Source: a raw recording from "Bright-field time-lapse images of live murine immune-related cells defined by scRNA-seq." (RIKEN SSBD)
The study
The depositors filmed single live mouse cells in bright field, then isolated each with an automated cell picker and profiled it by single-cell RNA sequencing, which gave its type. One set covers three cell lines (T cell, leukemia, hematopoietic progenitor); the other covers primary peripheral blood mononuclear cells (CD4+ T, CD8+ T and B cells).

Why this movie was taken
It is one recording of many in a collection pairing label-free images with sequencing-defined cell types, and was not chosen for any event. It shows one primary cell typed as CD8+ T. No treatment, stimulus or control is recorded; medium, temperature and substrate are unknown. Nikon Ti2-E inverted microscope, 20x objective, one focal plane, greyscale transmitted light: brightness is optical contrast and depends on focus, not a reporter. 30 frames, 1 min apart, 0 to 29 min; no printed clock or scale bar. The field is a 32 x 32 µm crop, enlarged 4x (bicubic) from 100 x 100 pixels, 0.08 µm per pixel as shown, with fixed contrast and no frames dropped or averaged. The crop appears re-centred on the cell in each frame (inferred), so travel across the dish cannot be read.

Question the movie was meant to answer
What do the outline, size and internal texture of this CD8+ T cell look like in bright field, and do they change over 29 min?

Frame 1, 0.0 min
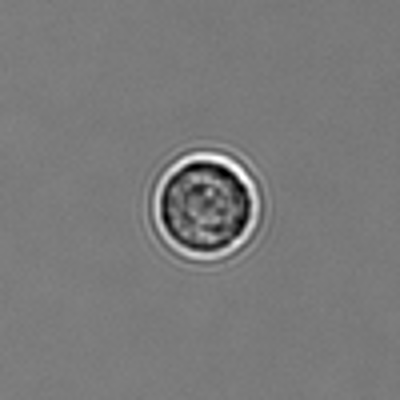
A CD8+ T cell is a circulating lymphocyte that uses its T-cell receptor, with CD8 as co-receptor, to inspect peptides on MHC class I. Once activated, it can become a killer of infected or tumour cells. In the resting state, known from other work, a large nucleus with patches of condensed chromatin fills most of the cell, leaving a thin shell of cytoplasm with a few mitochondria. Cortical actin and myosin under the membrane hold the cell round. Chemokine or integrin signals can break that symmetry, giving a leading edge and a trailing uropod, while antigen makes the cell flatten and, over a day or so, enlarge. With no recorded stimulus, this movie asks only whether outline, size and texture hold steady over 29 min; the CD8+ identity comes from sequencing, not from the image.

At the start the cell is unpolarised and probably resting: it is almost circular, about 7–8 µm across, with no lamellipodium, uropod or bleb, and no neighbour touching it. Its unbroken, strongly refracting edge suggests an intact, rounded cell that is not spread, though it does not prove viability. The mottled interior probably combines chromatin clumps and overlying organelles, which one focal plane cannot separate. The bright and dark rings are diffraction, not membrane layers.

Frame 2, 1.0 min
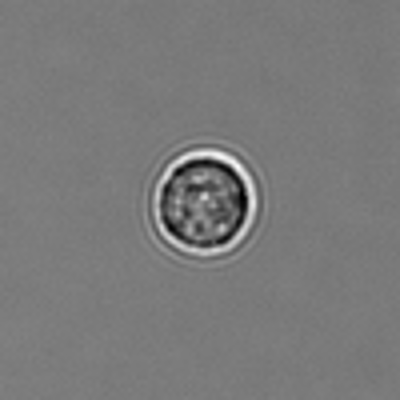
The T cell holds its round shape while its contents shift. Its outline stays circular at the same diameter, within what these pixels can resolve, and it puts out no protrusion. This fits a cortex under even tension and gives no sign of polarising or spreading, though one minute is short for either.

Inside, the mottling is partly redrawn. A small bright spot near the centre, with a dark patch beside it, may be the same pair as before, but the dark patch at the opposite side has given way to a differently placed one, and the darker stretches along the rim have also moved. Chromatin domains in an interphase nucleus usually shift little in a minute, so the likelier causes are a weakly attached cell rolling or tilting, mitochondria and vesicles moving in the thin cytoplasm, or a small focus change. Two frames cannot separate these; a pattern turning as a unit would favour rolling.

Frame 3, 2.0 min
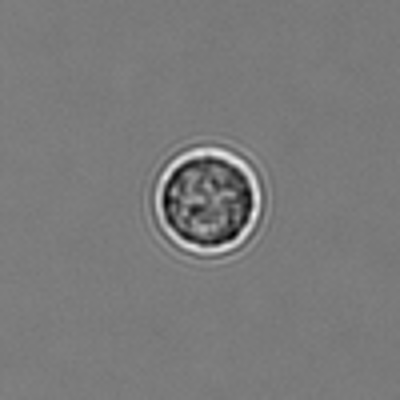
The T cell keeps its spherical, unpolarised form while its interior is rearranged again, more thoroughly than in the first minute. Its diameter is unchanged within resolution and its edge carries no bleb or lamellipodium, so its cortex still shows no sign of a break in symmetry.

The compact central bright spot and the dark band beside it are no longer recognisable. Short bright bars and a dark patch off-centre have taken their place. No simple turn in the image plane maps one pattern onto the other, which argues against the cell spinning flat like a disc. It could still be rolling about a tilted axis, which would bring a different part of the nucleus and its thin cytoplasmic shell into focus. Organelle movement could add to this. The refracting edge looks much the same, making a large focus change less likely, but a small one could still redraw such fine texture. With one-minute gaps, individual structures cannot be tracked, so rolling remains a guess.

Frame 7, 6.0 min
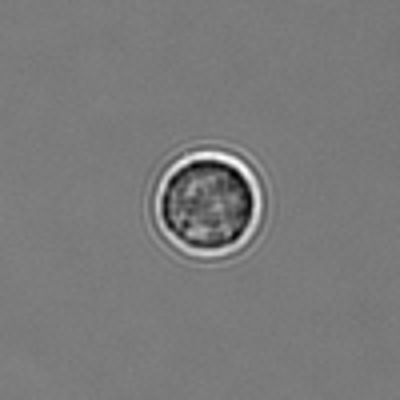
The T cell stays rounded and unpolarised through 6 min, but its cortex is not perfectly even. The same flank is flattened at 3 and 4 min, leaving the cell 0.3–0.5 µm longer than wide; a shallow dent marks another part of the edge at 5 min, and the outline is nearly circular again at 6 min. No bleb, lamellipodium or uropod grows from these distortions, and the mean diameter does not change measurably. Small local shifts in actomyosin tension could cause them, as could a slightly irregular cell turning to show a different profile. This softens the earlier reading of evenly spread cortical tension.

The interior is redrawn every minute, so fully that no feature can be followed. The fringes around the cell barely change meanwhile, which argues against large focus jumps. Turning of the whole cell is the better guess: by calculation, a free sphere of this size in watery medium would tumble roughly 35–40° about each axis per minute from thermal motion alone. Organelle movement could add to it. The texture at 6 min is lower in contrast but no finer, which is not evidence of chromatin decondensing or the cell activating.

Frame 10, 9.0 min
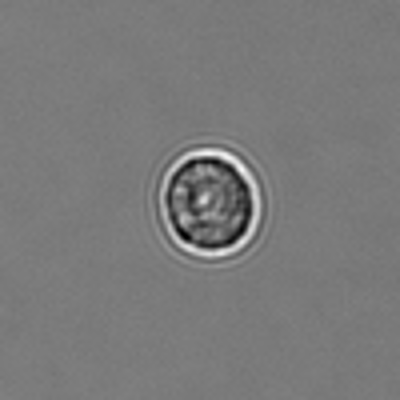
The T cell is still rounded and unpolarised, but its outline keeps shifting, and by 9 min it is clearly oval. A blunt corner beside a flattened flank appears at 7 min and is mostly gone a minute later. At 9 min another flank is flatter and the cell is about 0.8 µm longer than wide, roughly a tenth of its diameter and the largest distortion so far. No end forms a lamellipodium or uropod, so this is not yet polarisation. Small, changing imbalances in cortical actomyosin tension could produce such distortions, but so could a slightly non-spherical cell turning to show another profile. Whether the oval shape persists will be more telling than its appearance in one frame.

The interior is again redrawn each minute. The compact bright spot with a dark band beside it at 9 min recalls the pair at the start, but the intervening frames give no continuous track, so it cannot be called the same organelle or evidence of a full roll.

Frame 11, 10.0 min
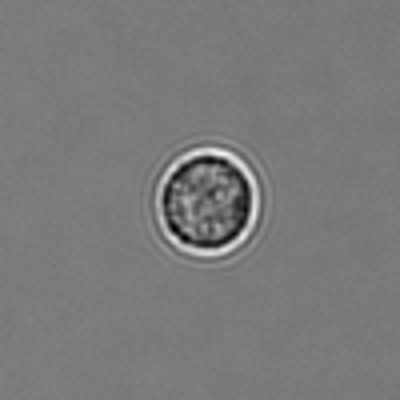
The T cell regains a rounder profile, so the oval at 9 min was brief and did not begin a lasting front-rear axis. The flattened flank curves outward again, leaving the cell about 0.4 µm longer than wide, half as oval as a minute ago and with its long direction turned by roughly 30°. No lamellipodium, uropod or bleb appears. An elastic cortex evening out its actomyosin tension could restore the shape this quickly. So could a slightly irregular cell turning, and the outline alone cannot decide between them.

Inside, the strong central spot and its dark flank give way to finer, weaker mottling, with a smaller bright-dark pair off-centre that cannot be identified as the same structure. The dark rim stays thickest, and the bright edge strongest, toward much the same side as in most earlier frames, while the texture beneath keeps no such memory. Uneven illumination explains this better than cytoplasm gathered there, so it says little about whether the cell rolls.

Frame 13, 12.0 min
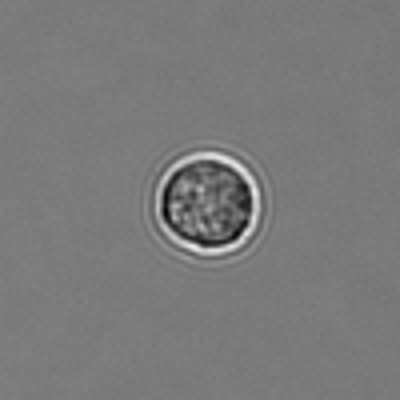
The T cell is still rounded and unpolarised, and its outline keeps changing. It is nearly circular at 11 min, about 0.3 µm longer than wide, so the distortion at 9 min has relaxed. By 12 min one flank has flattened, ending in a faint blunt corner, and the cell is again oval by 0.5–0.6 µm, with its long direction turned by more than 50° in that minute. No lamellipodium, bleb or uropod forms. Distortions that come and go in new directions suggest fluctuating cortical tension or changing views of a slightly uneven cell, not a step toward migration, which needs one axis to hold.

Inside, the mottling stays fine but is redrawn. A compact bright spot at 11 min lies about 1 µm from the one at 10 min, as a moving vesicle or mitochondrion might, but in so crowded a texture spots this far apart line up by chance, and it is gone by 12 min. A lasting bias of the rim toward one side probably comes from the illumination.

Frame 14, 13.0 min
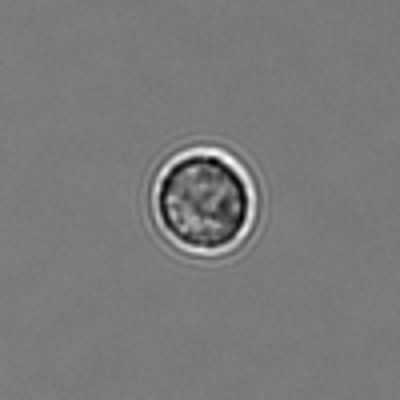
The T cell stays rounded and unpolarised while the shape irregularity moves to another part of its edge. The flank flattened at 12 min curves out again, a different flank straightens, and the cell stays oval by about half a micrometre, but its long direction has turned by 40–50°. No lamellipodium, bleb or uropod marks either end. An oval that changes direction within a minute fits either fluctuating cortical tension or a slightly uneven cell turning, and gives no sign of a stable front-rear axis.

The interior changes from fine specks to broader, smoother patches, and the dark rim becomes more even. A slight focus shift could do this, as could a turn that brings larger chromatin masses or overlapping organelles into view; it is not evidence of chromatin remodelling. A dark patch now lies about 1 µm inside one flank, but it cannot be identified with anything in the previous texture, so it says nothing about rolling.

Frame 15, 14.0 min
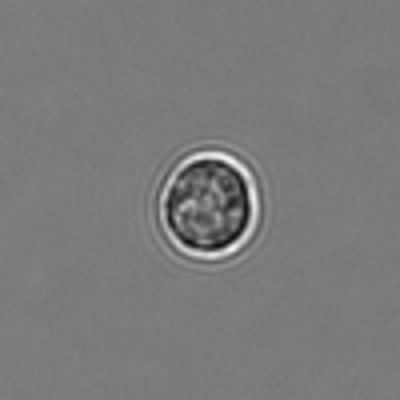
The T cell becomes a little more oval but still shows no polarised front or rear. It is about 0.6 µm longer than wide, similar to 13 min, yet its long direction has turned by 35–40°, so this is not one oval persisting over two frames. Two flanks are now flattened and one end is slightly tapered. No lamellipodium, bleb or uropod forms there. In other work, T cells polarising to chemokine set up an axis within a few minutes (PMC12457651); an axis that swings this far each minute does not resemble that. Uneven cortical actomyosin tension could squeeze the cell in changing directions, as could an irregular cell turning its narrower side to view.

The mottling is finer again and fully redrawn. A dark patch lies near one flank about half a micrometre from one seen at 13 min, but such near-coincidences are expected by chance in this texture, so it neither supports nor excludes a roll.

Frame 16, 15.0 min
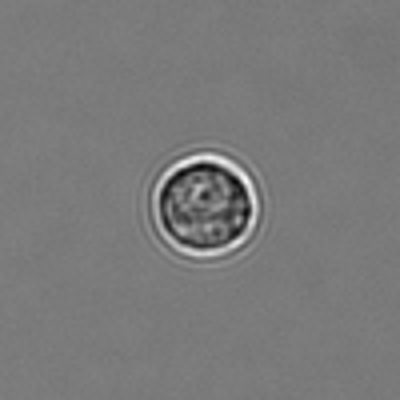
The T cell switches its oval to the opposite direction, so the elongation at 14 min was not the start of a lasting front-rear axis. It shortens along its former long dimension by roughly 0.3 µm and widens across it by about 0.5 µm, leaving it 0.4–0.5 µm longer the other way. One shoulder is slightly flattened, with no lamellipodium, bleb or uropod. Opposite changes in length and width would fit a cell of constant volume redistributing its cortical tension. A slightly flattened or egg-shaped cell tumbling to a new orientation would look the same, and the outline cannot separate the two.

Inside, a bright bar beside a compact dark spot and a broad dark band replace the earlier mottling, with no structure that can be followed. Tilting, organelle movement and a slight focus shift all remain possible, and the texture alone gives no evidence of activation.

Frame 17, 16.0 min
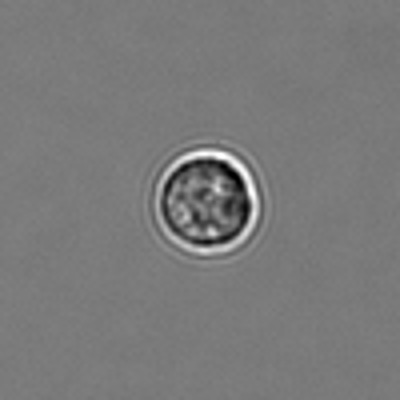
The T cell rounds up and stays unpolarised: the oval of 15 min is lost and the cell is now only about 0.2 µm longer than wide. Its length and width change in opposite directions by about 0.1 µm, too little to measure reliably. The shoulder that was slightly flattened at 15 min is now more clearly straight, but no lamellipodium, bleb or uropod forms there. A local difference in cortical tension could hold this facet for a minute, as could an irregular cell facing roughly the same way.

Inside, however, the broad dark band has broken into separate patches, and a bright spot now lies nearer the flattened shoulder; neither it nor the former central dark spot can be traced. So the outline gives a hint of continuity that the interior does not share. The darker rim and brighter edge beside the flat stretch face the side where they are usually strongest, so illumination probably contributes, and they do not show cytoplasm or actin gathering there.

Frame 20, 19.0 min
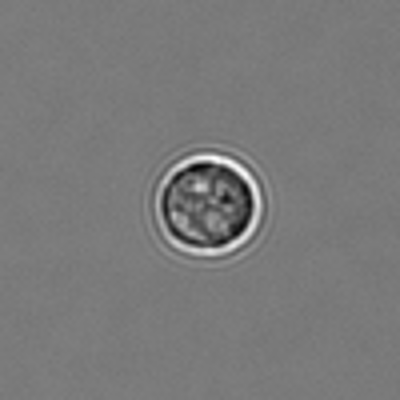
The T cell first rounds out and then becomes oval again, without polarising. The flattened shoulder of 16 min curves outward by 17 min, when the outline is close to circular, and only faint facets show at 18 min. By 19 min the cell has shortened one way and widened the other, leaving it 0.5–0.6 µm longer than wide, as oval as at 14 min but in a different direction. Its mean diameter holds, and no lamellipodium, bleb or uropod forms. Shifting cortical tension or an uneven cell turning could each remove the shoulder and then produce the oval.

The interior is redrawn at every step: faint streaks at 17 min, a compact dark spot against the rim at 18 min, then broader patches with a different dark spot well inside at 19 min. The two spots lie more than 3 µm apart, so linking them as one organelle would be a guess. Such complete turnover beneath an edge of steady size fits tilting or organelles moving through focus, and by itself gives no evidence of activation or chromatin remodelling.

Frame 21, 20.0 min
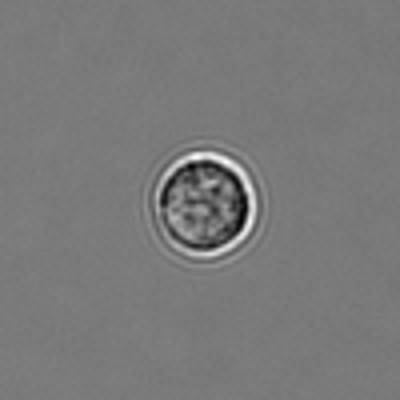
The T cell's elongation switches direction within a minute, so the oval at 19 min was another passing distortion, not an emerging front-rear axis. It narrows along its former long dimension by about 0.3 µm and widens across it by about 0.4 µm, ending only 0.2–0.3 µm longer the other way. No lamellipodium, bleb or uropod forms. Opposite changes without growth fit shifting cortical tension around a constant volume, though an irregular cell turning could also swap its apparent long axis.

The broad internal patches break into finer mottling, and the dark rim is interrupted for a short stretch on one flank, where the bright edge is also faintest. A compact dark spot and a bright patch now sit side by side, but neither can be tied to the ones seen at 19 min, because spots about 1 µm apart match by chance in this texture. Their new arrangement therefore cannot tell organelle movement from a turn of the whole cell.

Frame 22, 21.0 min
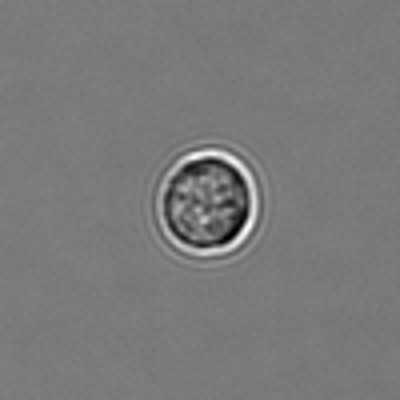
The T cell becomes more oval but remains unpolarised. It narrows by about 0.2 µm while its length holds, so the slight elongation of 20 min grows to about half a micrometre in nearly the same direction. That makes it one of the few distortions to keep its direction for a second frame, but the size is within the cell's usual flicker and neither end forms a lamellipodium, bleb or uropod. Cortical tension that stays uneven for a minute could do this, as could an uneven cell that happens to turn little.

Inside, the mottling is redrawn, and the pattern as a whole is unrelated to that of 20 min. A compact dark spot about 0.4 µm from an earlier one and a dark patch near another are near-coincidences expected by chance, so they do not show that the cell held still. A new bright spot off-centre could be a vesicle or mitochondrion entering focus, but its origin cannot be traced.

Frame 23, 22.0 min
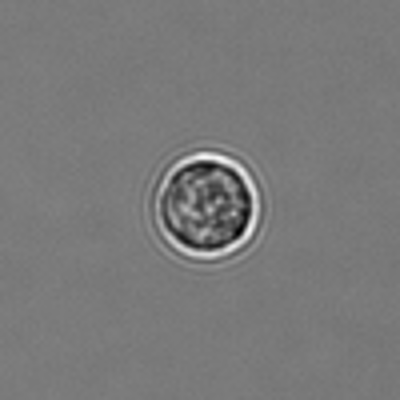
The T cell rounds up again and stays unpolarised, so the narrowing at 21 min was another passing distortion. It widens by roughly 0.3–0.4 µm while its length shrinks by about 0.1 µm, leaving it only 0.2 µm longer than wide. No lamellipodium, bleb or uropod forms. A change this small does not show growth. Cortical tension evening out, or a slightly uneven cell tilting, could explain it.

Inside, the compact dark spot and the dark patches of 21 min are no longer recognisable. Several small bright spots now lie near the centre and toward one flank; they could be vesicles or mitochondria in focus, but none can be traced to an earlier one. A thickened stretch of dark rim stays on much the same side as before, while everything inside it changes, so optics probably fixes it there.

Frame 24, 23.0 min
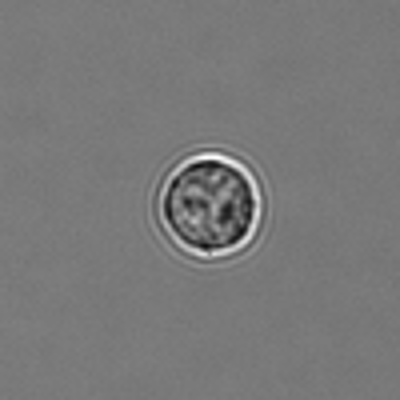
The T cell stays rounded and unpolarised, with length and width both within about 0.1 µm of a minute ago. No lamellipodium, bleb or uropod forms. Two tiny dark nicks now interrupt the bright refracting edge on different flanks, the clearer one beside a small thickening of the dark rim. A small surface fold, a microvillus or a vesicle pressed against the membrane could do this. Microvilli on lymphocytes are typically 50–350 nm wide (PMC7516127), at or below what this image resolves, so neither nick can be called a protrusion yet.

Inside, the scattered bright spots of 22 min give way to broader dark patches on either side of a paler strip, the largest about 1–2 µm across. None can be traced to earlier structures. The patches could be chromatin clumps or overlying organelles brought into view by a tilt or small focus shift. As similar switches between fine and coarse mottling have occurred before, this one gives no evidence of chromatin condensation or activation. The thickened rim partly persists on its previous side, which still does not rule out tilting.

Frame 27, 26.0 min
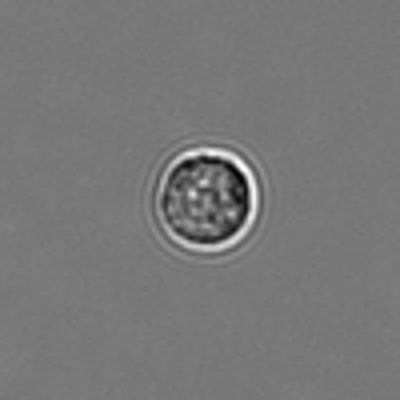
The T cell stays unpolarised, and the surface nicks seen at 23 min do not develop into protrusions. The clearer nick is still in almost exactly the same place on the edge at 24 min, then is lost by 25 min, when fainter ones interrupt other flanks; at 26 min the bright edge is continuous. A small membrane fold or a vesicle under the membrane could do this. If it is one structure fixed to the surface, the cell hardly turned between 23 and 24 min, which counts against steady tumbling in that minute. Meanwhile the cell becomes about half a micrometre longer than wide at 24 min, then rounds to about 0.3 µm by 25 and 26 min, with overall size unchanged.

The two broad dark patches break up by 24 min into finer mottling, which is redrawn at 25 min. At 26 min two compact bright spots lie about 1 µm apart near the centre, possibly vesicles or mitochondria entering focus, but neither can be traced back. The patches' loss within a minute makes lasting chromatin condensation an unlikely explanation for them; tilting, organelle movement or a small focus shift fits better.

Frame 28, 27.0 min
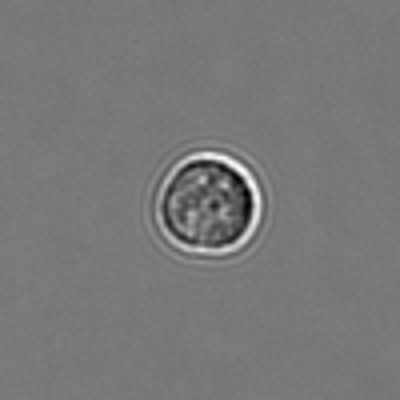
The T cell becomes more angular and more oval but stays unpolarised. It widens by roughly 0.3 µm and shortens by about 0.1 µm, which leaves it nearly half a micrometre longer one way than the other, in a different direction from the faint elongation of 26 min. Its mean diameter is unchanged, so this is redistribution, not growth. Two shoulders and one flank are straighter, giving blunt corners and a rounded-triangular outline, the most angular so far, yet no lamellipodium, bleb or uropod forms. Shifting cortical tension or an uneven cell tilting could produce these facets.

Inside, the mottling is redrawn. Bright spots near one shoulder and a compact dark spot, now almost central, lie within about 1 µm of earlier ones, but spots match this well by chance, so they cannot tell organelle movement from tilting. The dark rim stays thickest on its usual side, which optics probably explains, and nothing in the texture shows activation.

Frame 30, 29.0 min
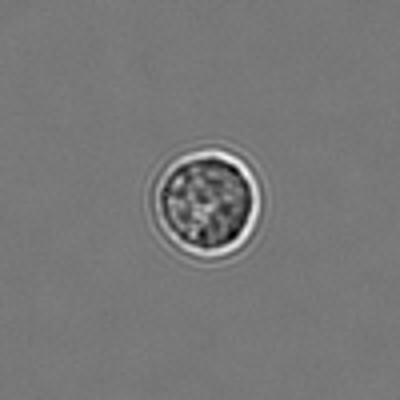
The T cell ends the recording rounded and unpolarised. At 28 min it keeps the direction and size of the oval of 27 min, and a straightened flank lies between two blunt corners. By 29 min it rounds up: its shorter dimension lengthens by 0.2–0.3 µm while the longer one shrinks by about 0.1 µm, leaving a difference of only 0.2–0.3 µm and a still faintly angular edge with one visible corner. A change this small does not show growth. Uneven cortical tension that partly relaxes could explain it, as could an uneven cell tilting.

The central dark spot is lost by 28 min, when a pale oblique streak crosses one side; by 29 min patches of stronger contrast replace it, none traceable. The dark rim is thickest near the corners at 28 min and elsewhere at 29 min, so edge curvature adds to the lasting bias that illumination probably gives it.

Over 29 min, the cell keeps its approximate size and round form, its long direction never settles, and its fine texture is repeatedly redrawn. This fits a resting lymphocyte, probably tumbling, but cannot exclude organelle movement or focus drift, or prove quiescence.

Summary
A CD8+ T cell circulates as a small, rounded lymphocyte and uses its T-cell receptor and CD8 to inspect peptides on MHC class I. From other work, actin and myosin under its membrane hold it round until chemokines, adhesion or antigen break that symmetry; chemokine can set up a front-rear axis within minutes (PMC12457651). A small round nucleus with condensed chromatin (PMC11164909) fills most of the resting cell, so bright-field texture probably mixes chromatin with mitochondria and vesicles in the thin cytoplasm.

In this movie the cell stays round and unpolarised, about 7–8 µm across, from 0 to 29 min. Its edge flattens or dents by tenths of a micrometre, and most distortions relax or change direction within a minute or two. The clearest oval, at 9 min, is about 0.8 µm longer than wide; others reach 0.5–0.6 µm at 12–14 and 19 min. Their long direction swings from frame to frame, for instance by about a right angle between 14 and 15 min, so no axis is established. Internal mottling is redrawn every minute. No lamellipodium, uropod, bleb or measurable growth appears. The cell is probably resting, but the images do not prove quiescence or viability.

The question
The movie answers the question partly. For outline and size the answer is fairly clear: the cell is nearly circular at 0, 17, 22 and 29 min, with similar diameter and a strongly refracting edge. Its mean diameter varies by a few per cent; a slow decline of about 0.1 µm goes with weakening fringes, so slight focus drift explains it as well as shrinkage. Its outline changes only by brief flattening or elongation of up to about 0.8 µm, near the limit of what 0.32 µm sampling can show. Texture changes repeatedly, from fine specks at 10–12 min to broad patches at 13 and 23 min, with no lasting trend. Roundness is not a signature of the type: among other recordings in this collection, one CD8+ cell elongates and trails a thin tail, another is knobbly and irregular, and a B cell stays round. The movie cannot say for certain whether rolling, organelle movement or focus drift redraws the texture.

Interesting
1. The cell's edge forms shallow facets that relax and reappear elsewhere (3–4, 12–16, 19–21 and 27–29 min). Overall, the outline in one minute does not predict the next. They could report fluctuating actomyosin tension in an unstimulated cortex, or an uneven cell turning. The recurrence is fairly certain, the cause is not. Faster, higher-magnification z-stacks with a membrane dye, with and without myosin inhibition, would separate them.

2. Internal texture turns over completely each minute: consecutive patterns are no more alike than patterns many minutes apart, even allowing for a flat turn, while the surrounding fringes change only slowly. Thermal tumbling of an unattached cell would be enough, since by calculation a free sphere of this size turns roughly 35–40° about each axis per minute; organelle movement or small focus shifts could add to it. Turnover is clear; its cause is probable at best. Labelling DNA and mitochondria in 3D would help: tumbling moves both together, whereas organelle movement shifts mitochondria relative to chromatin. Fixed, unattached cells would show thermal tumbling alone, and fixed beads on the glass would measure focus drift.

3. A tiny dark nick in the refracting edge keeps almost the same place at 23 and 24 min, then is lost. It may be a membrane fold, a microvillus or a vesicle beneath the membrane. If it is one structure, the cell hardly turned in that minute, which sits uneasily with steady tumbling. Confidence is low, because it spans little more than the sampling limit. Lattice light-sheet imaging of labelled membrane could resolve it.

